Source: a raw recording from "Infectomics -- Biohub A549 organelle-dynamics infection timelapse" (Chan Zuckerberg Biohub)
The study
An archive of live A549 human lung adenocarcinoma cells carrying fluorescent organelle reporters, imaged in 3D over time on the Mantis label-free and light-sheet microscope, uninfected or infected with Zika or dengue virus. With this marker, 8 uninfected and 8 dengue fields were filmed.

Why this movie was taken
It is one field of that collection, not chosen for what it shows; dengue virus, MOI 5. Top panel: light-sheet fluorescence, green = G3BP1 (cytosolic; gathers in stress granules), magenta = mCherry viral infection sensor. From general knowledge, not the record, such sensors are anchored in the endoplasmic reticulum and move into the nucleus when cut by the viral protease. Bottom panel: label-free phase, one plane, same field. 125 frames, 10 min apart, 4.5 to 25.17 h after infection (taking the archive's time as the first frame); 0.177 µm per pixel. One frame is empty (black). The fluorescence is a projection that may not span the full cell depth, at gamma 0.7 and fixed contrast; the brightest parts can saturate. Bleaching, drift and focus are uncorrected. Other C2 fields may overlap this one.

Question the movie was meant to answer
Do G3BP1 distribution, sensor location and cell appearance change over time after dengue virus is added, and if so when and in which cells?

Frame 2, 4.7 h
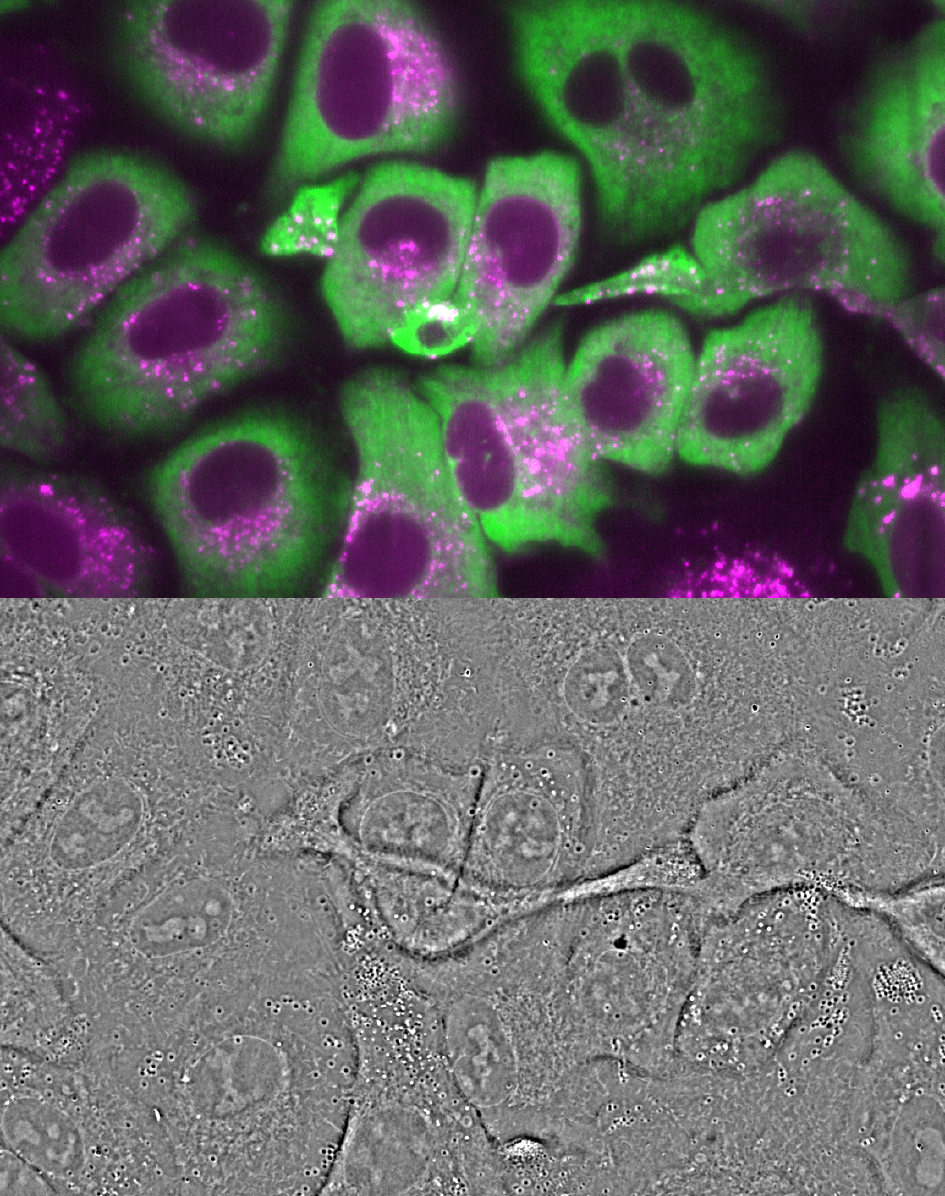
These are A549 lung epithelial cancer cells exposed to dengue virus about 4.7 h ago, each carrying its own readouts of infection and stress. G3BP1 is an RNA-binding protein that condenses with stalled mRNAs into stress granules when translation initiation is blocked. From other work, dengue replicates on remodelled endoplasmic reticulum and often suppresses these granules, so their absence would not prove that a cell is uninfected. The sensor should gain nuclear signal once viral protease has been made and cuts it.

At this point the cells look unstressed. G3BP1 is spread through the cytoplasm and excluded from nuclei, with no clear granules. The sensor sits mainly in perinuclear puncta, probably reporter held in Golgi or endolysosomal compartments, rather than in an obvious endoplasmic reticulum network. Nuclei already carry a dim, even sensor signal, so cleavage must be judged as a rise above this baseline. Some cells show the sensor with little or no G3BP1 reporter and cannot report on granules.

Phase shows intact nuclei with distinct nucleoli, and vesicles or lipid droplets clustered in several cells. One cell is binucleate. A thin, stretched cell appears to lie across its neighbours; its compact, bright G3BP1 segments probably reflect thickness or expression, not condensation.

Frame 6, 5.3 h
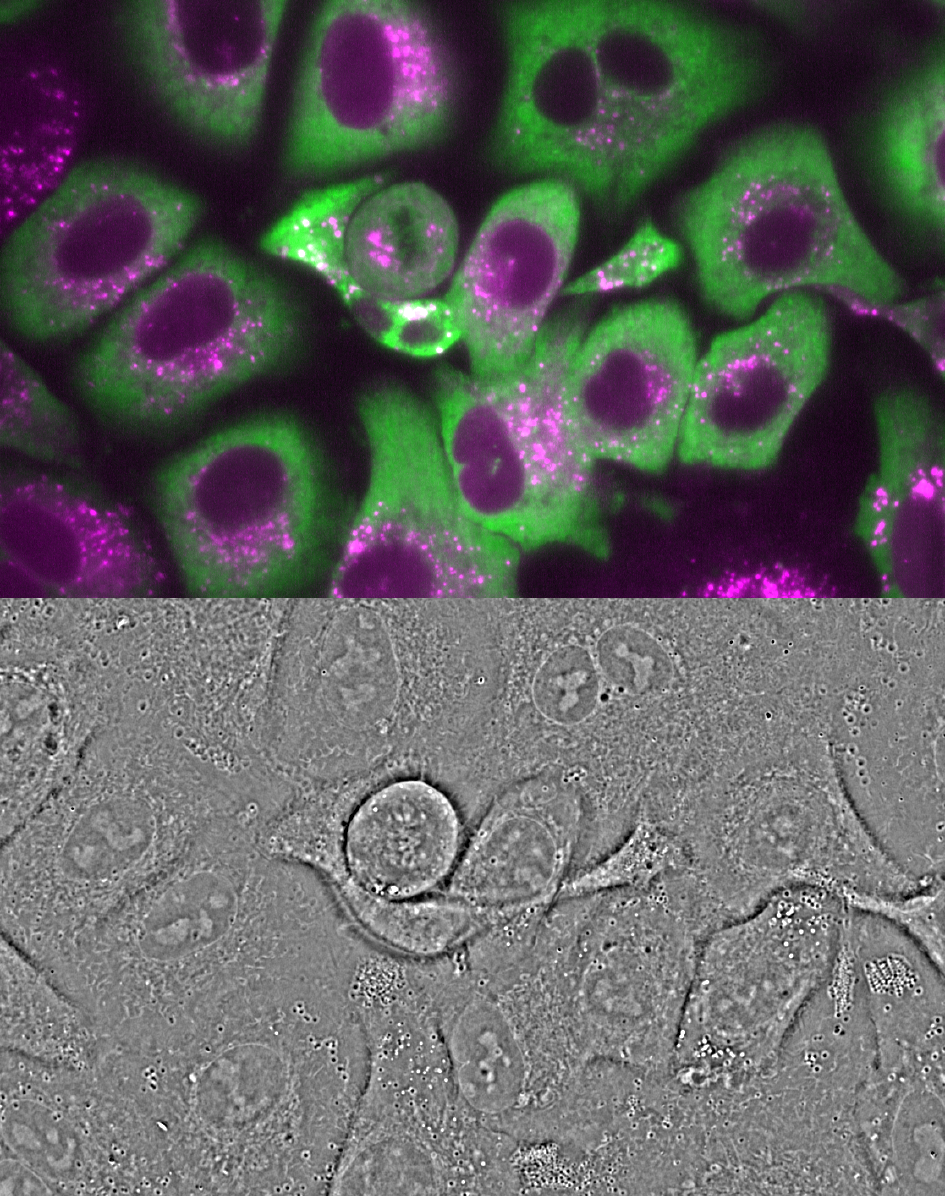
One cell, touching the stretched cell, has entered mitosis. Its nucleus was still intact at 5.0 h. By 5.2 h the nuclear envelope had broken down: the nuclear sensor pool lost its boundary and G3BP1 entered the former nuclear space. By 5.3 h the cell is a phase-bright sphere, and a G3BP1-poor bar, probably the chromosomes aligning in prometaphase or metaphase, lies between two unequal clusters of sensor puncta. Those vesicles are probably gathered toward the spindle poles by microtubule motors. Losing the nuclear sensor here reflects mixing, not protease activity, and the dimmer G3BP1 probably reflects rounding rather than degradation.

The stretched cell has pulled its far end away from its neighbour, and its separate bright segments now join around the mitotic cell, supporting one thin, draped cell.

Other cells keep diffuse G3BP1 and baseline nuclear sensor, so neither stress granules nor sensor cleavage is evident. Entering mitosis does not show whether this cell is infected.

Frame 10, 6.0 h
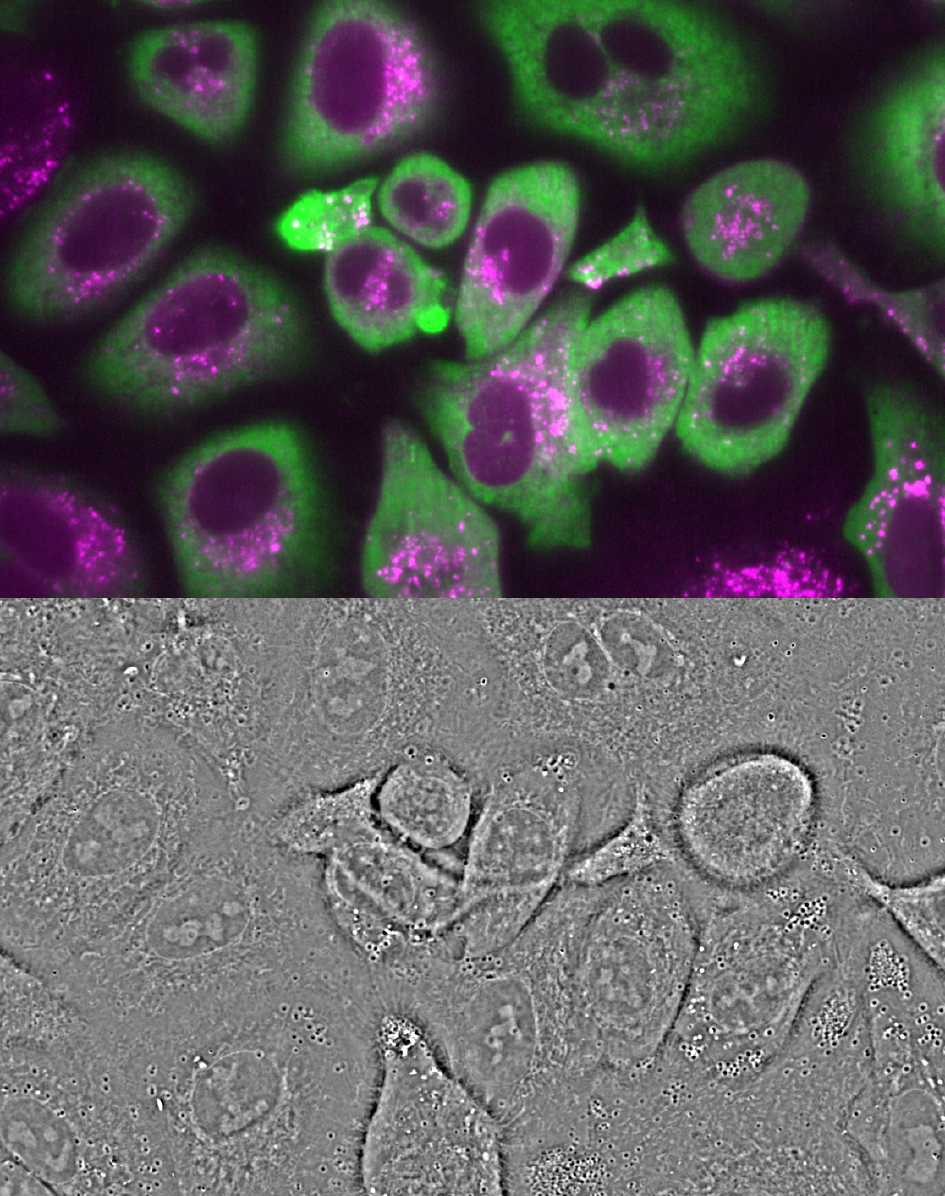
The mitotic cell completes division, and three neighbours pass through or enter mitosis, so at least these cells are still cycling about 6 h after dengue was added. In the first, G3BP1-poor chromosome masses separate by 5.5 h and two daughters are distinct by 5.7 h. By 6.0 h both have rebuilt nuclei that exclude G3BP1 and again hold the sensor. This return to baseline probably reflects reimport after envelope reassembly, not viral cleavage.

The cell at the upper edge rounds at 5.5 h, leaving retraction fibres, then respreads by 5.8 h with a lobed nucleus. It probably divided, with its sister out of view. The cell to the right rounds up and loses its nuclear boundary by 5.8 h; the lower cell follows by 6.0 h.

The stretched cell's middle segment shrinks to a bead several micrometres wide, probably gathered cytoplasm rather than a stress granule, as a daughter occupies that space. No convincing stress granules form elsewhere.

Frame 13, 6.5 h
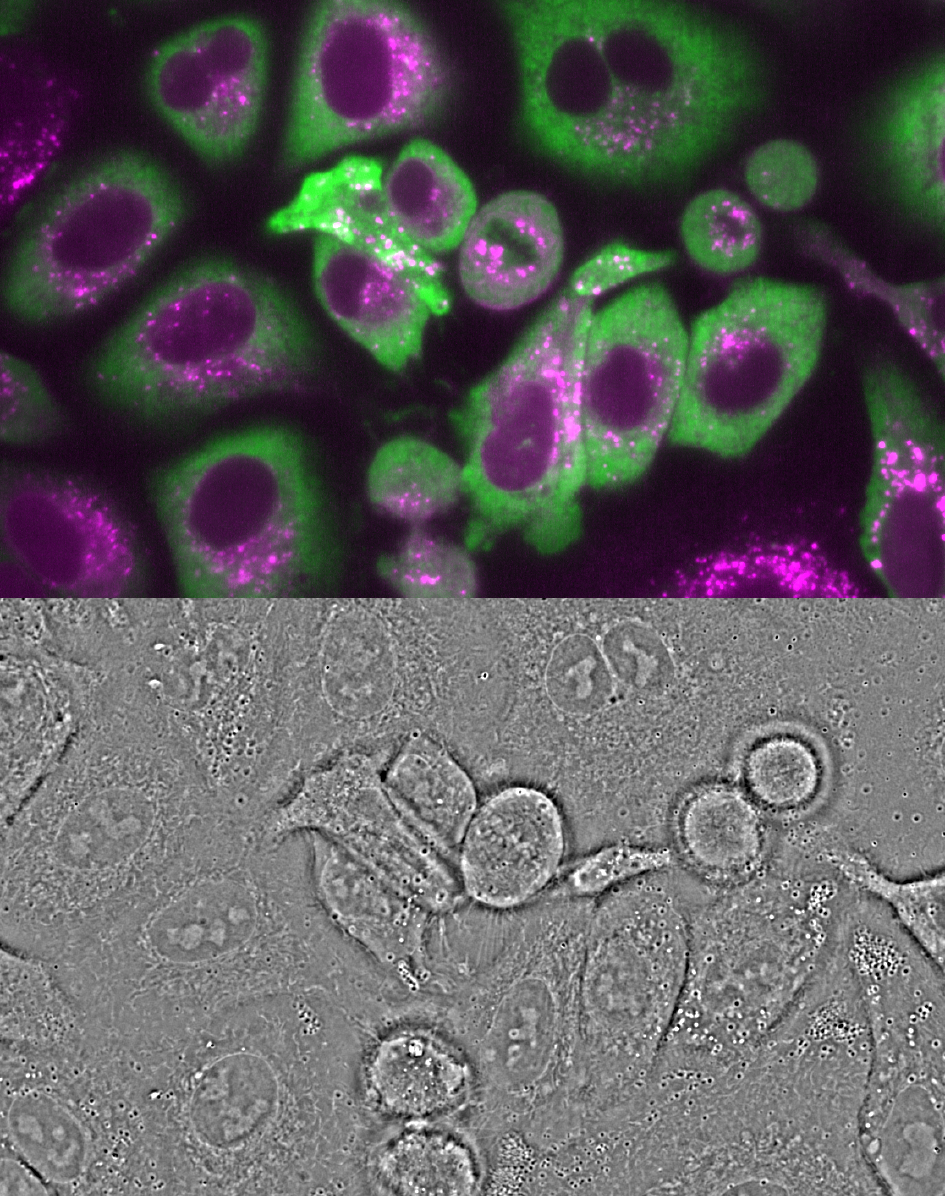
Division dominates this interval, so the cells' spindle and cytokinesis machinery is still working at 6.5 h. The right-hand rounded cell furrows at 6.3 h and forms two spheres by 6.5 h; one daughter shows nearly all the visible sensor puncta, through unequal inheritance or because the other's lie outside the imaged depth. The lower cell aligns a G3BP1-poor chromosome plate at 6.2 h, elongates at 6.3 h, and has two daughters joined at a narrow waist by 6.5 h. In the central elongated cell, puncta gather against the nucleus at 6.2 h, probably around centrosomes; its envelope then breaks down, and chromosomes align between two puncta clusters by 6.5 h.

The stretched cell spreads again over the first daughters, reconnecting its bead to the larger segment, which confirms gathered cytoplasm. The respread upper cell shows two nuclear lobes or nuclei, making failed cytokinesis an alternative to a hidden sister.

Neither stress granules nor a clear nuclear sensor rise is evident.

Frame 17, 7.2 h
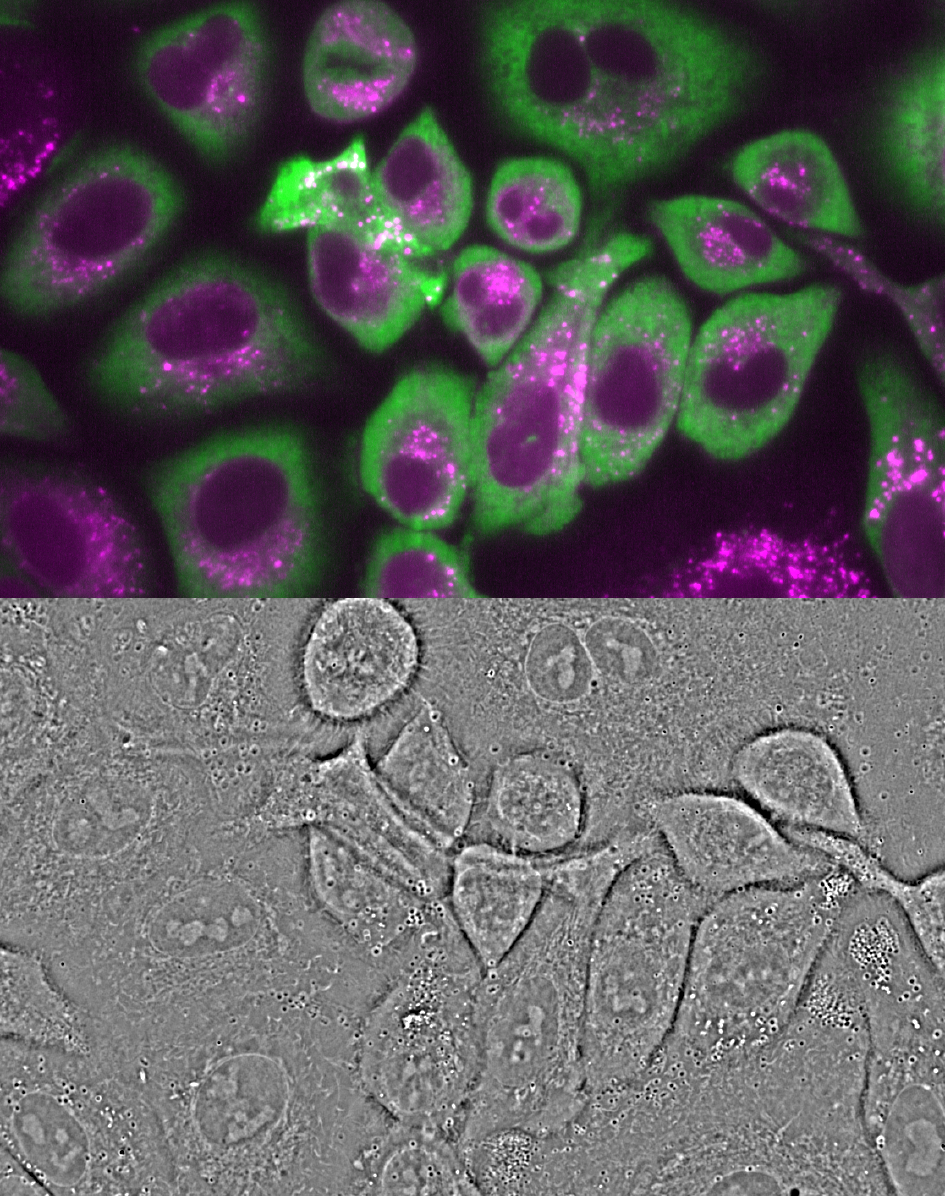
Three divisions finish in this interval and a new one begins, so at about 7 h these cells still run the whole mitotic programme. The central cell separates its chromosomes by 6.7 h and is two daughters by 6.8 h. Both have reformed nuclei by 7.2 h, indented around the clustered sensor puncta, probably vesicles gathered at the centrosome. The cell above the stretched cell loses its nuclear boundary by 6.8 h, rounds by 7.0 h and aligns a G3BP1-poor chromosome plate by 7.2 h.

The older daughters respread as their adhesions recover. In the lower pair's upper daughter, puncta on both sides of the nucleus collect mostly on the side away from its sister, probably as interphase microtubules reorganise the compartment. In the right-hand pair, the daughter that seemed to lack puncta shows them from 6.8 h, favouring limited imaging depth over unequal inheritance.

The new nuclei only regain baseline sensor, and G3BP1 stays diffuse: neither protease activity nor stress granules are evident.

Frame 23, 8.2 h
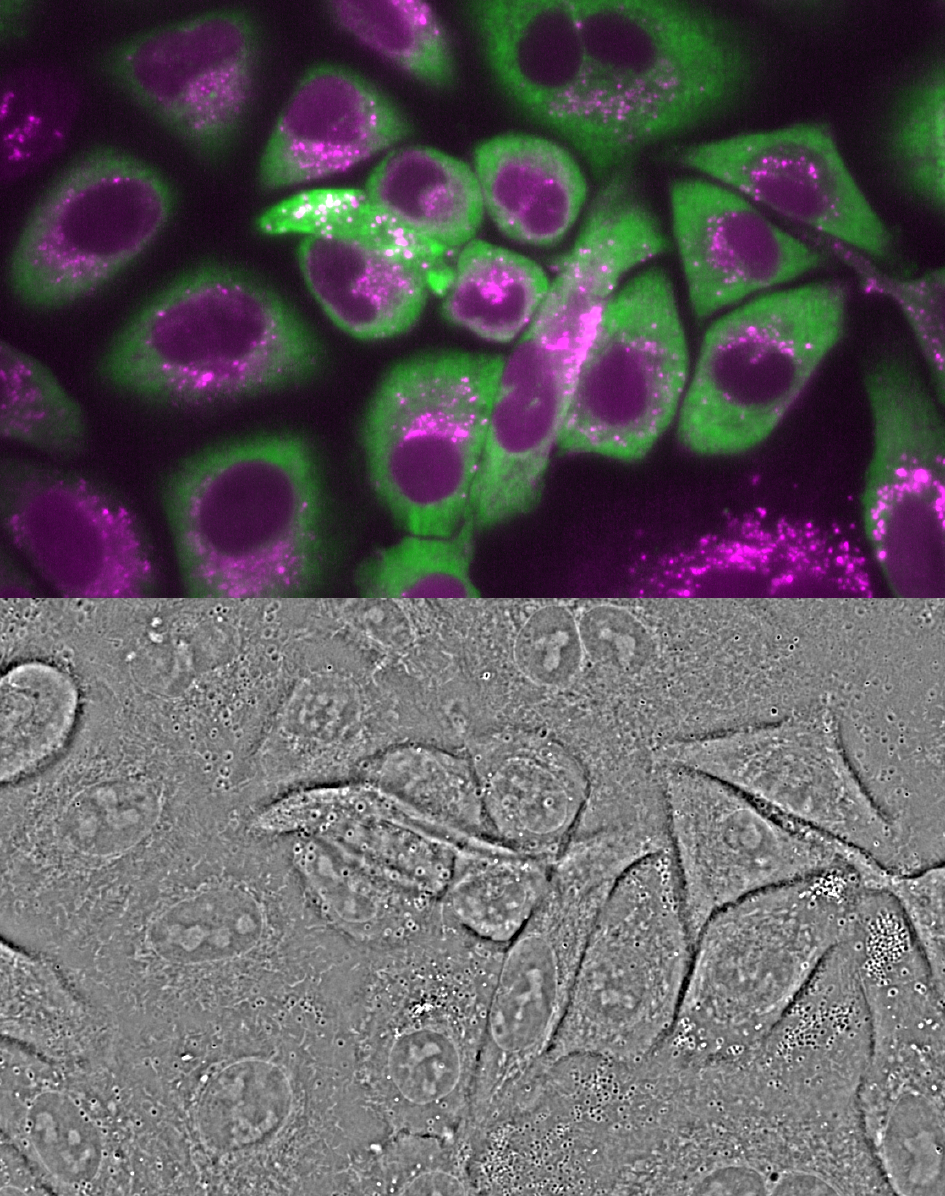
The cell above the stretched cell goes quickly from metaphase to two daughters, so anaphase and cytokinesis still work about 7 h after dengue was added. By 7.3 h two masses have separated, the lower one blebbing, as cortical tension often causes during division. Both have nuclei that exclude G3BP1 by 7.5 h, and the lower daughter is flat by 8.2 h. At the left edge, the sensor-only cell rounds up by 7.5 h and stays round, probably in mitosis, though detachment or early death remains possible.

Earlier daughters keep spreading and flattening, most clearly the right-hand pair, while the upper central daughter's lobed nucleus becomes fuller. The stretched cell withdraws its upper corner and narrows to a spindle, probably by losing an attachment and contracting.

In the elongated cell, sensor puncta pack beside the nucleus as the cell narrows. A fine G3BP1-containing streak within its nucleus is probably a cytoplasm-filled fold. Its slightly stronger nuclear sensor was already present at 7.2 h, so it is not evidence of cleavage. G3BP1 stays diffuse elsewhere.

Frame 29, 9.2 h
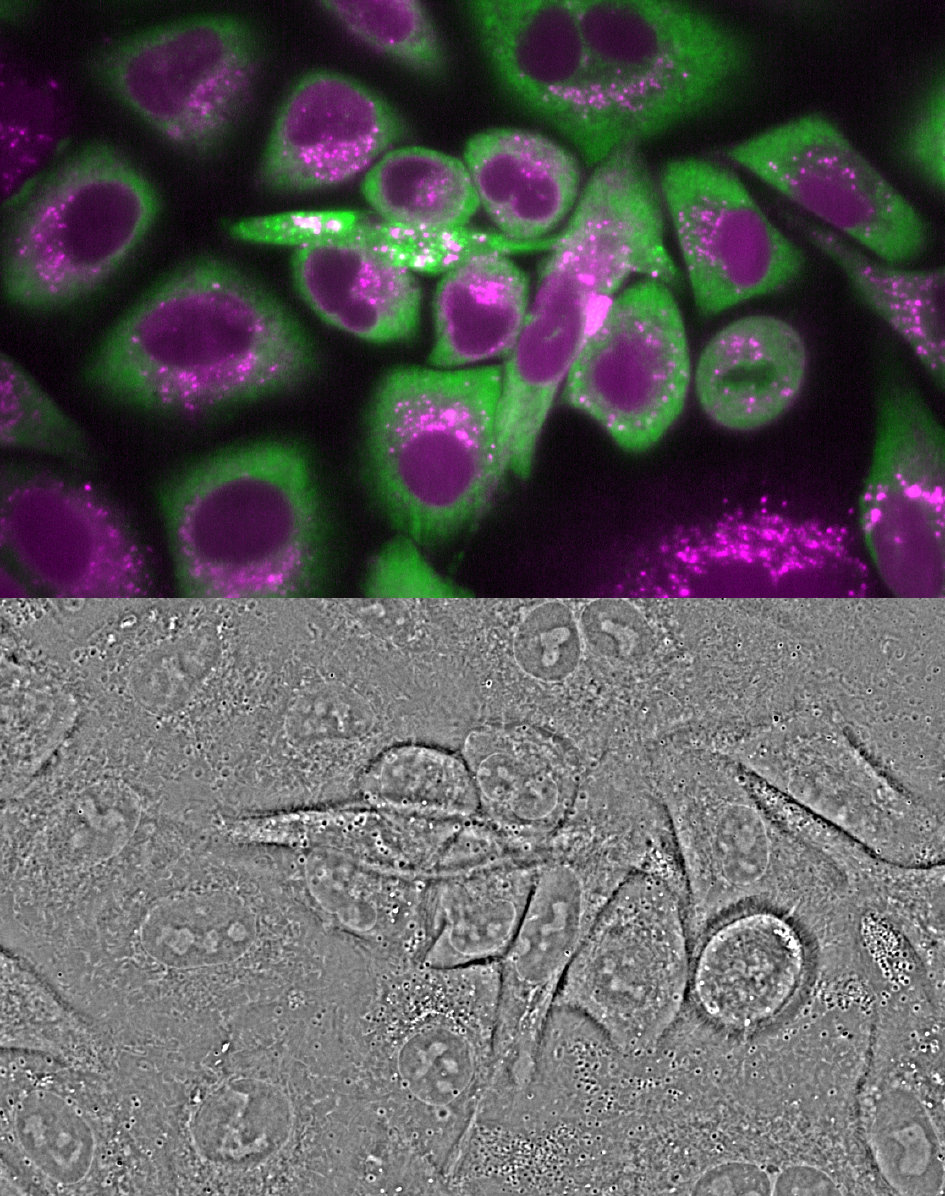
Another cell commits to division, so mitotic entry still works about 9 h after dengue was added. In the lower-right cell, the sensor puncta pack against one side of the nucleus by 8.8 h and sit in a deep nuclear cleft by 9.0 h, probably as centrosomal microtubules press on the envelope in prophase. By 9.2 h the envelope is gone, the cell is a phase-bright sphere, and a plate poor in G3BP1 marks the aligning chromosomes. Its nuclear sensor loss again reflects mixing.

The left-edge sensor-only cell flattens again by about 8.8 h, which favours completed mitosis over death, though no sister is identifiable.

The elongated cell withdraws its lower tail, leaving a thin fibre, while sensor beside its nucleus consolidates into a dense patch. This could be crowded vesicles, folded cytoplasm or aggregated reporter, so it does not establish infection. The stretched cell extends a thin process toward it across the daughters.

One right-hand daughter's nuclear sensor looks slightly stronger, too weakly to claim cleavage. No convincing stress granules appear.

